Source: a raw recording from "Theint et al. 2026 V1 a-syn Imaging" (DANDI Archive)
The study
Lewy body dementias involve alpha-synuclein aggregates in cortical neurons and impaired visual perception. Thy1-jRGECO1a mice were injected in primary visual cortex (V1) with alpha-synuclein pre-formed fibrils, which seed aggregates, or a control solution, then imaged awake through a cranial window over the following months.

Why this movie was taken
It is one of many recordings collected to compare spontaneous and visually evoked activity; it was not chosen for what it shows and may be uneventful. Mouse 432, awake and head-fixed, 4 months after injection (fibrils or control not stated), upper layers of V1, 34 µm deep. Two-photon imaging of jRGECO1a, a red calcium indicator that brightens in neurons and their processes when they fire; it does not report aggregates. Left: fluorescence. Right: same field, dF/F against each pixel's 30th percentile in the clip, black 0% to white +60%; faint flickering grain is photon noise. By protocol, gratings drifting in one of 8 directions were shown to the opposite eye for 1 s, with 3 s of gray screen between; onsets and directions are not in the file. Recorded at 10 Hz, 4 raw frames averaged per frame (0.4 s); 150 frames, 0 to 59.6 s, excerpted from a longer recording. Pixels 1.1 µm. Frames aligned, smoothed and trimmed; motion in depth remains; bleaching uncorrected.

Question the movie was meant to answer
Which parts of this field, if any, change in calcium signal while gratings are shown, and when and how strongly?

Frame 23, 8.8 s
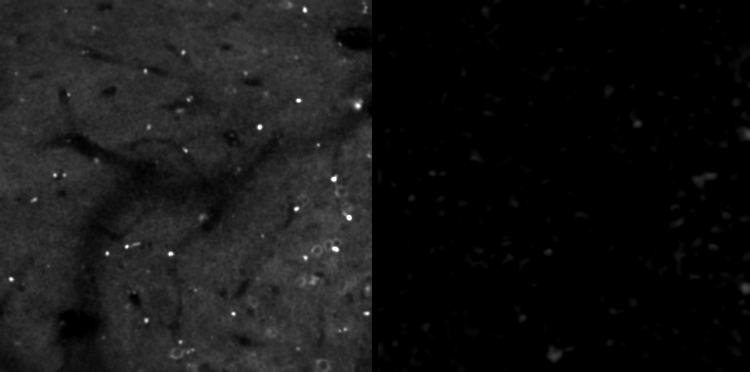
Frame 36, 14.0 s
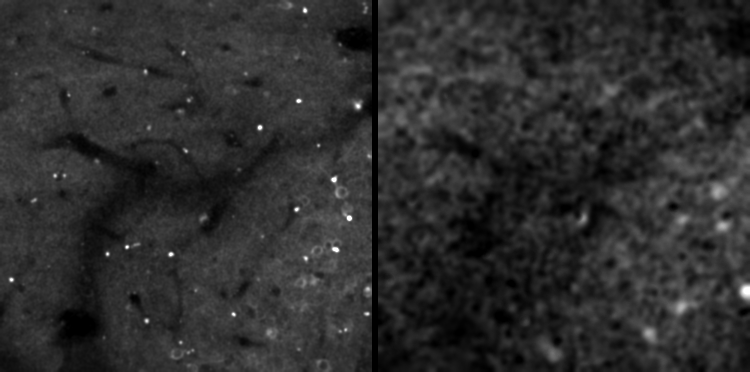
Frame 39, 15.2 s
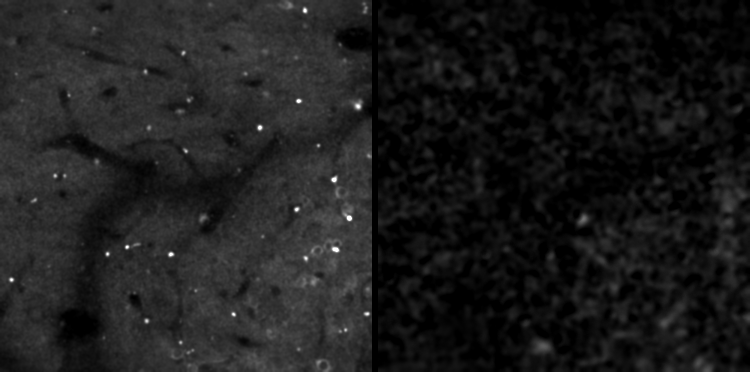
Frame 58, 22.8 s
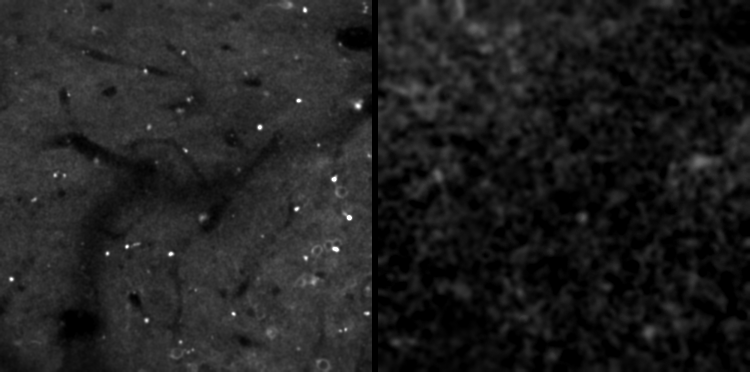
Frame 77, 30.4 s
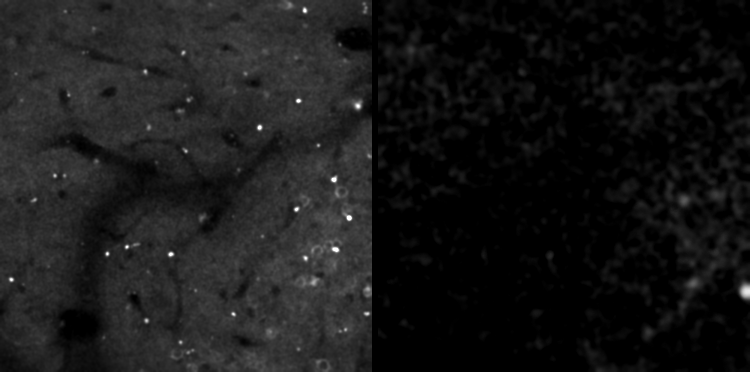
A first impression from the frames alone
Several activity patterns recur about 32 s apart, the length of one full set of eight gratings. The notes treat the missed cycles as tuning but do not test a longer repeat. The high margin site's early bouts at 7.6, 19.6 and 23.6 s each have a partner 32 s later, at 39.6, 51.6 and 55.6 s. In the sheets, 8.4 and 40.4 s look alike (high and lower margin sites active over a quiet field), and so do 20.4 and 52.4 s, and 23.6 and 56.0 s. By the notes' timing the neurite repeats from 4.0 to 36.0 s and from 24.0 to 55.6 s. Its 48.0 s flash is 32 s after a broad upper-field rise at 16.0 s, which follows the radiating upper-right processes at 15.6 s. Eight directions at 4 s each take 32 s, so a fixed direction order would replay the same tuned cells at this lag. That is an inference, because the order is not recorded. Only about 28 s of overlap exists, the matches were found after the fact, and some events do not match: the mid-margin run, the cluster at 33 and 37 s, and the high margin bout at 43.6 s.

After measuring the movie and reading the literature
Eight-grating order seems to repeat every 32 seconds
In two of five recordings of mice watching moving stripes the active cells clearly replay 32 seconds later, as expected if eight stripe directions were shown in one repeating order; in the recording that prompted the question, only one spot at the edge of the field looks that way and most of the field does not.

Visual cortex neurons answer some directions of moving stripes and not others. If eight directions, one every 4 s, always come in the same order, each tuned cell should fire at the same points of every 32-s cycle. The first reader proposed this from one movie.

First, what speaks against it. Across the main clip, the test fails: pairing the first seven trials with those 32 s later is no better than other pairings (p=0.49; the true partner is best in 0 of 7). The lower margin site, the field mean and 24 of 32 automatic sites outside the reader's areas show no repeat. The neurite gives one clear pair, one faint pair and a 48 s flash with no partner at 16 s.

One site fits well. At the upper right margin, bouts at 8.4, 20.0 and 23.6 s are followed by bouts at 40.4, 52.4 and 56.0 s. Correlation is 0.67 at 32 s, 0.02 at 28 s and 0.36 at 36 s, though 0.55 at 44 s. It survives motion regression (0.58). It was picked by eye, and correcting over 32 sites leaves p=0.145 for the best site. Alone it would be suggestive only.

Other recordings make it likelier. In 2 of 4 other grating movies, one from each mouse, trial patterns recur eight trials later at the smallest p the test allows, 1 in 5,040, with or without motion regression. In 16236317 the true partner is the best match in 6 of 7 trials, and frames 62 and 142 look alike by eye; in 16236030 in 5 of 7. Movie 16236023 is weak (p=0.025) and 16236314 negative (p=0.90). The spontaneous movie, from a third mouse, lacks the 4-s rhythm but reaches p=0.042 in one version, so weak p-values should not be counted.

A fixed, repeating order driving tuned cells is the best explanation for the two clear movies. The repeat is seen; the order is inferred, since no log exists. A slow internal rhythm is unlikely but was not tested in the same mice without stimuli. Likeness between trials three apart hints at a 135-degree step, but supposed opposite directions are not alike, so the order is not decoded. Small samples of the two clear movies pass the test 92-100% of the time, so the main clip's null is not simply too few sites.

Frame averaging and excerpting cannot make cell-specific patterns repeat at 32 s, but the excerpt leaves only seven pairs. Nothing here concerns alpha-synuclein. The source paper could not be opened. Fixed sequential presentation is ordinary practice (PMC9789112), and direction tuning in this mouse line is established (PMC6181368). What remains is a modest methodological point about two recordings.

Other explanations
1) Chance match picked afterwards in the main clip. For: family-wise p=0.145, whole-field tests null, 7 trial pairs only. Against: 3 of 3 pairs at the margin site, best of 70 shifts, and the same lag in 2 other movies. About 0.3 for the margin site, 0.5 for the neurite.
2) Common response to every grating. Rejected in the 2 clear movies, where the trial mean was removed; not excluded for the main field.
3) Motion, edge or focus. The margin site touches the frame edge. Its correlation with shift is 0.22/0.15 and with sharpness -0.05, and r stays 0.58 after regression; but the main clip's count of passing sites falls from 5 to 3. Does not explain the 2 clear movies (p unchanged). Depth motion is only proxied by sharpness.
4) Slow internal, behavioural or vascular rhythm near 32 s. Against: different cells in different trials and the same lag in two mice; the spontaneous movie has no 32-s peak, but it is one movie of a different mouse and its regressed p is 0.042, so this is weakened and not closed. About 0.05.
5) Order random or different in the main and 16236314 recordings. Cannot be excluded: 32-site samples of the clear movies pass 92% and 100% of the time, so too few sites alone is not a sufficient excuse for the null here; weaker tuning or more neuropil at 34 um is an untested alternative.

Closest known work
PMC9789112 (opened in passages) is nearest: awake mouse V1, two-photon, eight drifting directions 'presented in sequential order (0, 45, ... 315 degrees)'. Same: a fixed repeating cycle of eight gratings, which must replay tuned cells. Differs: GCaMP6f, 4 s on/10 s gray, order stated. Left as new: only that in 2 unlabelled recordings of this dataset the repeat can be read back from the calcium signal.
PMC6181368 (opened in passages): Thy1-jRGECO1a layer 2/3 cells tuned among eight grating directions; anaesthetised, trial averages, no repeat-lag analysis.
PMC9981605 (opened in passages): predictable against random grating sequences change tuning gain in V1; matters if order was fixed.
PMC8643497 (opened in passages): cortical calcium imaging after alpha-synuclein seeding; the passage returned concerns whisking epochs, not gratings.
PMC10849505 (not opened, abstract opening): sequence learning in V1.

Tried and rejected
Whole-field lag correlation with quadratic detrending: biased to long lags, and gave p=0.002 at one phase in the spontaneous movie; replaced by high-pass, removal of the common 4-s response, and finally by pairing only trials 1-7 with 9-15, which is free of lag bias. Distance-3 effect was seen before it was tested, so exploratory. Not possible: 64- and 96-s lags, direction log, spontaneous recording of mice 432 or 973.
Processing: no duplicate frames, saturation 0.05%. Four-frame averaging (0.4 s) and the excerpt cannot create a 32-s repeat of cell-specific patterns; measurements used the fluorescence panel, not the rendered dF/F. The 60-s excerpt does limit the test to 7 trial pairs, and 8-bit contrast, smoothing and residual depth motion limit weak sites. Single-plane imaging, no projection.

